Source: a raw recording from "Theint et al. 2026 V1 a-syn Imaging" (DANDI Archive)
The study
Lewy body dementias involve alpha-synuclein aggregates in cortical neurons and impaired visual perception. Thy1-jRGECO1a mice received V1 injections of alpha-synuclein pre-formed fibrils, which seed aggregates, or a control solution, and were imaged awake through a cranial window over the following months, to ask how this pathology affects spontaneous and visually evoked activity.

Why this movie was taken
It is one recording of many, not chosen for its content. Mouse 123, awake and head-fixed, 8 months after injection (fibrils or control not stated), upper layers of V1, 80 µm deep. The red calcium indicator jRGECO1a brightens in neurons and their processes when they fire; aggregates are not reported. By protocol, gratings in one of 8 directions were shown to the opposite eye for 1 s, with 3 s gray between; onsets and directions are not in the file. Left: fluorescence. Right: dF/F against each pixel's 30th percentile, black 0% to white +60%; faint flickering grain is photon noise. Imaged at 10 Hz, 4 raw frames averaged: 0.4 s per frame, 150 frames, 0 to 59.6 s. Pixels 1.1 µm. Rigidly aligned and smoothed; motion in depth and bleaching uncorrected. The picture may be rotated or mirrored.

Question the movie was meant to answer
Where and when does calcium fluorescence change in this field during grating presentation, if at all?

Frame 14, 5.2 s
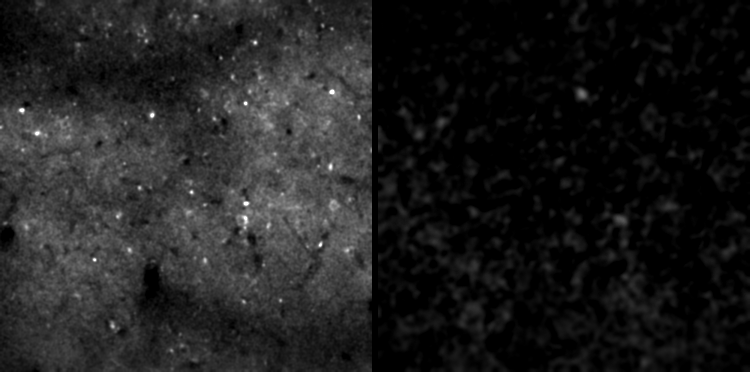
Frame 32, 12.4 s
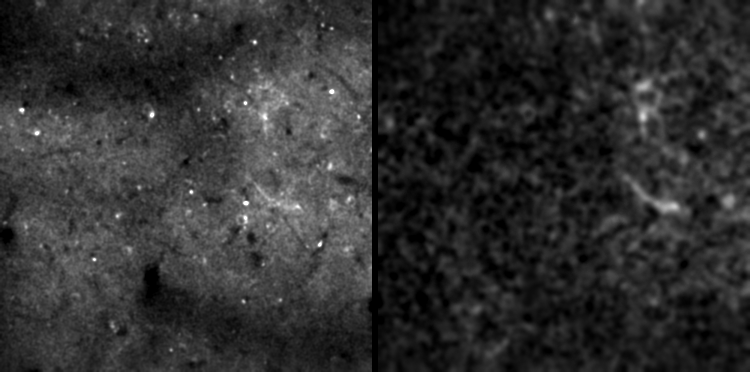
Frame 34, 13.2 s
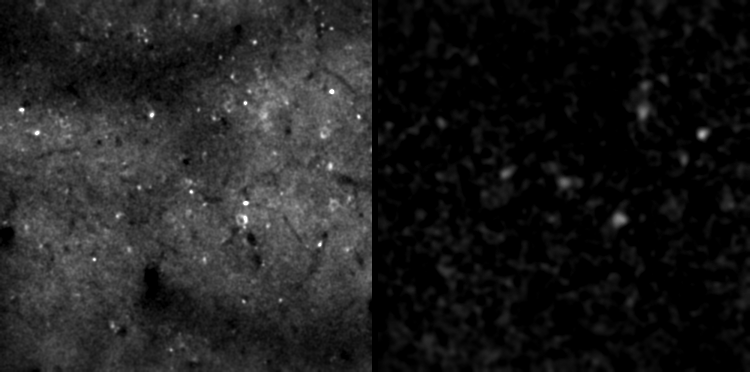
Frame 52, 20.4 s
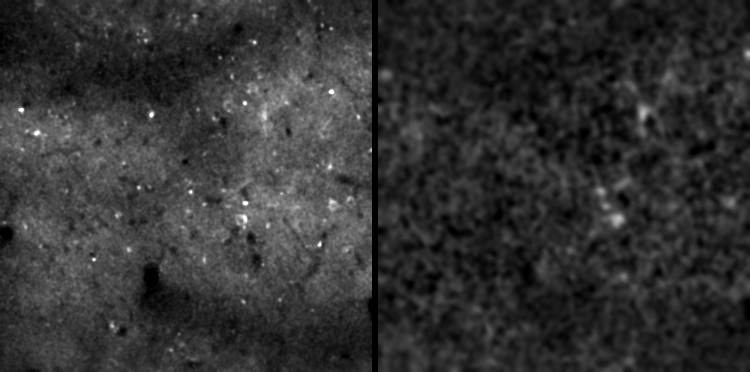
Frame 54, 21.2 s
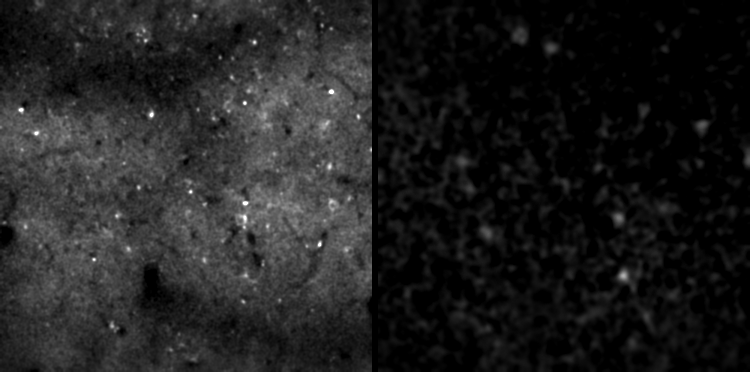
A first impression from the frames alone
Neuropil troughs recur at one point of the 4 s cycle, perhaps more tightly than peaks. Frames and notes: marked neuropil lows at 5.2, 13.6, 21.6, 25.2, 33.2, 41.2 and 53.6 s all fall 1.2-1.6 s into an arbitrary 4 s cycle counted from movie start, while peaks also occur elsewhere (22.8-23.6, 31.2, 43.2, 50.0 s). Established: the gratings repeat every 4 s, and the sensor is fast enough to fall within one frame. Inference: a stimulus-timed pause or suppression after a response may be more reliable than the excitation, with spontaneous peaks added on top. Caveats: I chose the troughs, other lows (27.6, 30.4, 51.2, 59.2 s) miss this phase, and onsets are unknown.

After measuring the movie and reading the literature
Brain glow follows stimulus clock; dips not special
In mouse visual cortex the background calcium glow rises and falls with the four-second timing of the striped pictures, but the dark dips are not shown to be better timed than the bright peaks, and in this movie the dip goes no lower than the usual level between pictures.

Recorded onsets, a gray-screen movie and a calcium-insensitive signal, which the reader's idea needs, are not available here. Neuropil is the tangle of fine neuronal processes between cell bodies; its calcium glow reports summed local activity. The reader saw the glow dip repeatedly at one point of the 4 s stimulus cycle and proposed a stimulus-timed pause more dependable than the excitation.

The dips exist: six of seven listed frames are low across all four quadrants. But 5.2 s is not a deep low and the deepest frame, 51.2 s, misses the phase. Of the 11 deepest minima, six share two adjacent phase bins, which chance can give (p=0.11).

The 4 s rhythm is genuine: 4 of 4 grating movies from two mice, and 0 of 2 black-screen movies. By raw frame number the four share a phase (p=0.026), as if the stimulus programme started with the recording. Different pixel masks and removing image similarity leave the rhythm intact. The change scales with local brightness, unlike stray screen light. Display scaling and 0.4 s averaging cannot make a rhythm confined to grating movies, though averaging coarsens its timing. Axial movement and blood absorption are not fully excluded.

The tightness claim is not supported. Troughs are significantly tighter than peaks in 0 of 4 grating movies; peaks are in 1 of 4, and the main movie leans to peaks without significance. For the eight largest local extrema peaks are clearly tighter, main and pooled, but with twelve the pooled CI reaches zero. Against this, troughs are locked in mouse 123 at 200 um when the highest frames are not, pooled troughs have some lock (p=0.021), and removing image similarity tips the main movie slightly towards troughs. Artificial 8% dips are recovered but 4% dips are not.

Nor is a pause seen in this movie. The signal drops in 13 of 15 cycles, but to the level of the later gray screen (lower in 7 of 15; p=0.93). The fast fall fits the indicator's half-decay of 110-180 ms. The simplest reading, inferred, is an evoked response ending over ongoing fluctuations.

A loose end is mouse 123 at 200 um, about 5% below later gray (p=0.035). One field of mouse 122 is similar without significance and another goes the other way, so an undershoot varying between fields is possible but weakly supported.

Grating-driven V1 neuropil signals are already published (PMC5519560). The source paper could not be opened, and injection group is not stated, so nothing here bears on alpha-synuclein.

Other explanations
1) Stimulus-timed suppression more reliable than excitation (reader's inference): troughs significantly tighter in 0 of 4 grating movies; main dip not below gray; trial SD does not differ significantly by phase in 6 of 6 movies (main p=0.135). For it: two movies lean this way, and main does after image similarity is removed. About 6%.
2) Post-grating undershoot in some fields, not tighter than the peak: mouse 123 200 um -5.0% vs later gray (p=0.035) and -6.1% vs preceding gray (p=0.021); mouse 122 depth not given -4.9% (p=0.10); mouse 122 70 um +2.9%. 1 of 4 grating movies, uncorrected. About 25% for some field, about 5% for main (it can coexist with the best explanation).
3) Stray screen light: expects a constant offset; the change scales with baseline in 4 of 4 grating movies. About 3%.
4) Stimulus-locked brain movement: in-plane shift is flat with phase and the lock survives removal of image similarity in 4 of 4 grating movies; axial motion is not fully excluded. About 5%.
5) Blood absorption: multiplicative, so not excluded by the brightness test; the fast fall argues against it (inference). About 5%.
6) Selection: the listed trough times are within chance (p=0.11), but the 4 s lock is not.

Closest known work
Nearest: PMC5519560 (passages read), mouse L2/3 V1, drifting gratings with gray between: neuropil responses strong, coherent across the field and more reliable than cells (Fano factor 5-20 times smaller). Same: field-wide grating-driven neuropil signal over shared fluctuations. Differs: OGB/GCaMP6s, and reliability of response size against cells; no trough-versus-peak timing in the passages read. Left as new: only that comparison, which came out without support.
PMC6181368 (passages read): Thy1-jRGECO1a V1 responses to gratings, half-decay 110-180 ms; same indicator and promoter, cells rather than neuropil.
PMC4537103 (passages read): biphasic V1 activity after brief flashes in awake mice; differs in a late activation after 17-50 ms flashes, not evident in the LFP for flashes above 200 ms.
PMC6527544 (abstract opening only; not opened): stimulus onset reduces trial variability in macaque; related idea, different measure.

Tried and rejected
Reader's time list: 5.2 s is not a deep low and deeper lows were set aside. Tightness by frames, local extrema and one extreme per cycle: none shows troughs significantly tighter; my own wording that peaks are at least as tight was too wide and is dropped, since the frame-wise difference in main has a CI spanning zero. SD by phase: no significant heterogeneity. Largest one-frame falls versus rises: falls locked in pooled grating movies (R=0.34, p=0.004), rises less so (R=0.21, p=0.11), neither in main (p=0.18, 0.35). Processing: the left panel was used, so the display's dF/F baseline and black floor cannot make the lock; 0.4 s averaging divides 4 s exactly and cannot create it in grating movies only, but it coarsens timing to 0.4 s and may hide finer differences. The clip is 60 s (15 cycles) of a 150 s recording, which limits power. Additive light, in-plane motion, duplicate frames and saturation rejected.

